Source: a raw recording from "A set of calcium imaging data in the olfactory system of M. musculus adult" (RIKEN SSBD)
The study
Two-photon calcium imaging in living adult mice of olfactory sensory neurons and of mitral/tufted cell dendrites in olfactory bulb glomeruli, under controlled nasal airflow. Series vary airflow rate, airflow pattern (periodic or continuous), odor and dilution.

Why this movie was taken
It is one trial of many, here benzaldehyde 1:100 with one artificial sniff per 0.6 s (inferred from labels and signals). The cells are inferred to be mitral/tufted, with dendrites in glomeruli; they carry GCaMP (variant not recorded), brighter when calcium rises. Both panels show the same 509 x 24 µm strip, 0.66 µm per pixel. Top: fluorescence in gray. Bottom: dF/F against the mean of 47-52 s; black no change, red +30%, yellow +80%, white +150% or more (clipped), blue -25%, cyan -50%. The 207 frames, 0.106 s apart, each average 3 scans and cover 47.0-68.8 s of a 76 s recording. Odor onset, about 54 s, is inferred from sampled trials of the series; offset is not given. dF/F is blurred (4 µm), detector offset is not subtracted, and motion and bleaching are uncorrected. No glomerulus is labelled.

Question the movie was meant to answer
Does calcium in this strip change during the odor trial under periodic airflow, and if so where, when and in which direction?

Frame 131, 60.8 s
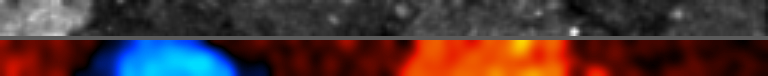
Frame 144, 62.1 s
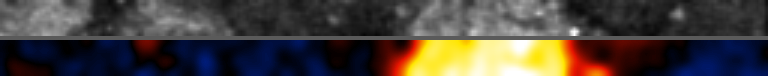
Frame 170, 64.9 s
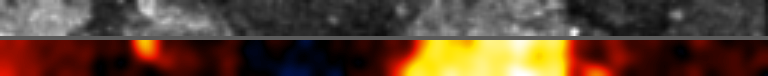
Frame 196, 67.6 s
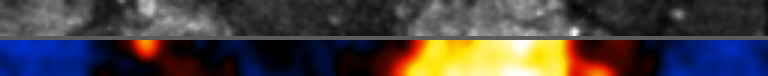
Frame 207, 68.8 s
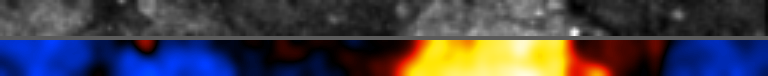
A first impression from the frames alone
The second patch re-enters the sniff cycle at nearly opposite phase after odor. Before odor its dendrites trailed the ends by about 0.07 s. From 61.6 s they peak in the ends' troughs on about a dozen sniffs, with peaks growing to about +38% at 65.2-65.8 s and then fading. The shift is near half a cycle, far beyond the 0.1 s frame time and the air-only lag. Inhibition that dominates just after each pulse, late excitation, or a change in which cells (tufted or mitral) supply the signal could cause it. If real, a past odor changes sniff timing in a glomerulus as well as its activity level, so recent odor history would alter a phase code.

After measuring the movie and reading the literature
After an odor, one patch pulses between sniffs
In a single mouse trial with artificial sniffs, one patch of olfactory-bulb dendrites that pulsed almost together with its neighbours before an odor (12 of 12 pulses) went nearly silent during the odor, then returned pulsing about half a sniff out of step (13 of 13 pulses) until the movie ended; why is not known.

First, what is missing: no repeat, air-only trial or recorded airflow was available. So the finding is one patch in one trial, and its cause is untested.

Within that limit it is clear. The two ends of the strip keep a steady 0.597 s rhythm before and after odor. Before odor the second patch trails the left end by 0.07-0.11 s on 12 of 12 pulses. At odor onset it flashes, then sinks and is nearly silent at 60.5-61.4 s, as the odor-driven third patch collapses. It returns at the wrong time: 13 of 13 pulses trail by 0.30-0.39 s, and in 13 of 13 cycles it rises within one frame of the ends' fall. Correlation with the ends turns from about +0.7 to nearly -0.8.

The reversal is not produced by the handling of the data. Frames average three scans but leave 5.6 frames per cycle, and every patch shares them. The color panel repeats the result, as do six sub-blocks and scatter subtraction. Movement is similar before and after odor, though depth focus was not measured. A simulated recovery with the old phase gives 22-33 ms lag. Pre-odor sliding lags span 52-69 ms, post-odor 290-370 ms.

Some measurements complicate the story. The lag grows by 80 ms before levelling, and the fitted frequency of the patch is slightly below that of the ends. The fifth patch also shifts, less strongly. Phase during suppression cannot be determined: its sign depends on how scattered light is subtracted. The fourth patch shows a weak but significant reversed rhythm, yet it had been excited by odor, so prior suppression is not a requirement. I could not reproduce the stated +38% amplitude on a calibrated scale.

I lean towards lingering inhibition of the early drive with late release, at 0.4. Leftover odor is the main rival, since the fourth patch stays bright. Changed sensory input or unmasked mitral cells also fit, though the published resting mitral-tufted gap of about 0.12 s is too small alone. The first reader's observation stands; that odor history changes a phase code remains a proposal, with timing shown and cause not.

The nearest paper opened, PMC13066794, reports seconds-long rebound after odor as activity level. What remains is the sniff phase of the rebound. The probable source has odor-related phase as its subject by title, but I could not read it and it may plot this trial. I class it as a new case of a known kind, to be checked first in sister trials of Figure 8/S8.

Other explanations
1. Residual odorant or slow sensory-neuron kinetics (about 0.3). For: fourth patch stays high after inferred offset and hardly follows sniffs. Against: strongly driven third patch is back near baseline by about 61 s. Not excluded.
2. Sensory neurons inhibited by odor, then driven in another part of the airflow cycle (about 0.1). Inputs not imaged; not excluded.
3. Change of contributing cells, early tufted to late mitral (about 0.1). For: putative mitral cells fire later at rest (268.6 vs 150 ms, PMC7378796). Against: that gap (~0.12 s) is below the ~0.24-0.3 s shift; six sub-blocks all reverse together, which does not exclude intermixed dendrites.
4. Phase wandering without odor (about 0.05). Against: pre-odor sliding lag spans only 52-69 ms. No air-only trial; the reader's own refutation test could not be run.
5. Rhythm close to but not locked to sniffs (about 0.03). For: slightly low fitted frequency. Against: lag levels for over 4 s.
6. Motion (under 0.03): sniff-locked lateral shift 0.05-0.3 display px, similar before and after odor. Focus shift in depth was not measured directly; ends and beads give no sign of it.
7. Trend bias (under 0.02): simulated old-phase patch with the real slow recovery returns +22 to +33 ms.
8. Scattered light: subtracting gap or third-patch signal leaves -260 to -265 ms after odor.
9. Clipping or repeated frames: none that matter.

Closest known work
Nearest opened: PMC13066794 (opened). Awake mouse mitral/tufted glomeruli show long-lasting OFF responses anticorrelated with ON responses, including rebound after suppression. Same: seconds-long aftereffect. Differs: activity level; no sniff-phase reversal in passages read. Left as new: the sniff phase of the rebound, in one patch.
PMC7378796 (opened): odor advances putative mitral spikes by about 60 ms during odor; no post-odor phase in passages read.
PMC5719977 (opened by keyword): history-dependent mitral responses; no sniff phase found.
PMC3610170 (opened by keyword): apparent offset responses can follow altered sniffing; the ends' steady rhythm argues against that here.
PMC3432043, PMC3027679 (opened by keyword): respiratory patterns and flow; no post-odor reversal found.
PMC5179112 (abstract only): respiration-locked excitation then inhibition.
Iwata 2017 and Patterson 2013 (odor afterimage, PNAS) not opened, and either could contain it.

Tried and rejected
Tests that could not be run: repeats, air-only trials, airflow reference, cell-type or input imaging, drug block. Tests run: motion (after a failed library call in 7), duplicates and saturation, ramp-bias simulation, pixel map, sub-blocks, scatter subtraction, color-panel repeat, free frequency, harmonics, control frequencies and sliding pre-odor lag. Harmonic check: second harmonic of the patch is 0.10-0.19 of the first, so no hidden double pulse. Averaging: three scans per frame leave 5.6 frames per cycle, and both panels and all patches share the same frames, so averaging, strip cropping or smoothing cannot reverse one patch alone. The excerpt ends at 68.8 of 76 s, so recovery of phase is unseen. Odor offset (~60.3 s) is inferred from third-patch collapse. Rejected as evidence: patch phase during odor. Ten searches found no report of post-odor antiphase re-entry.

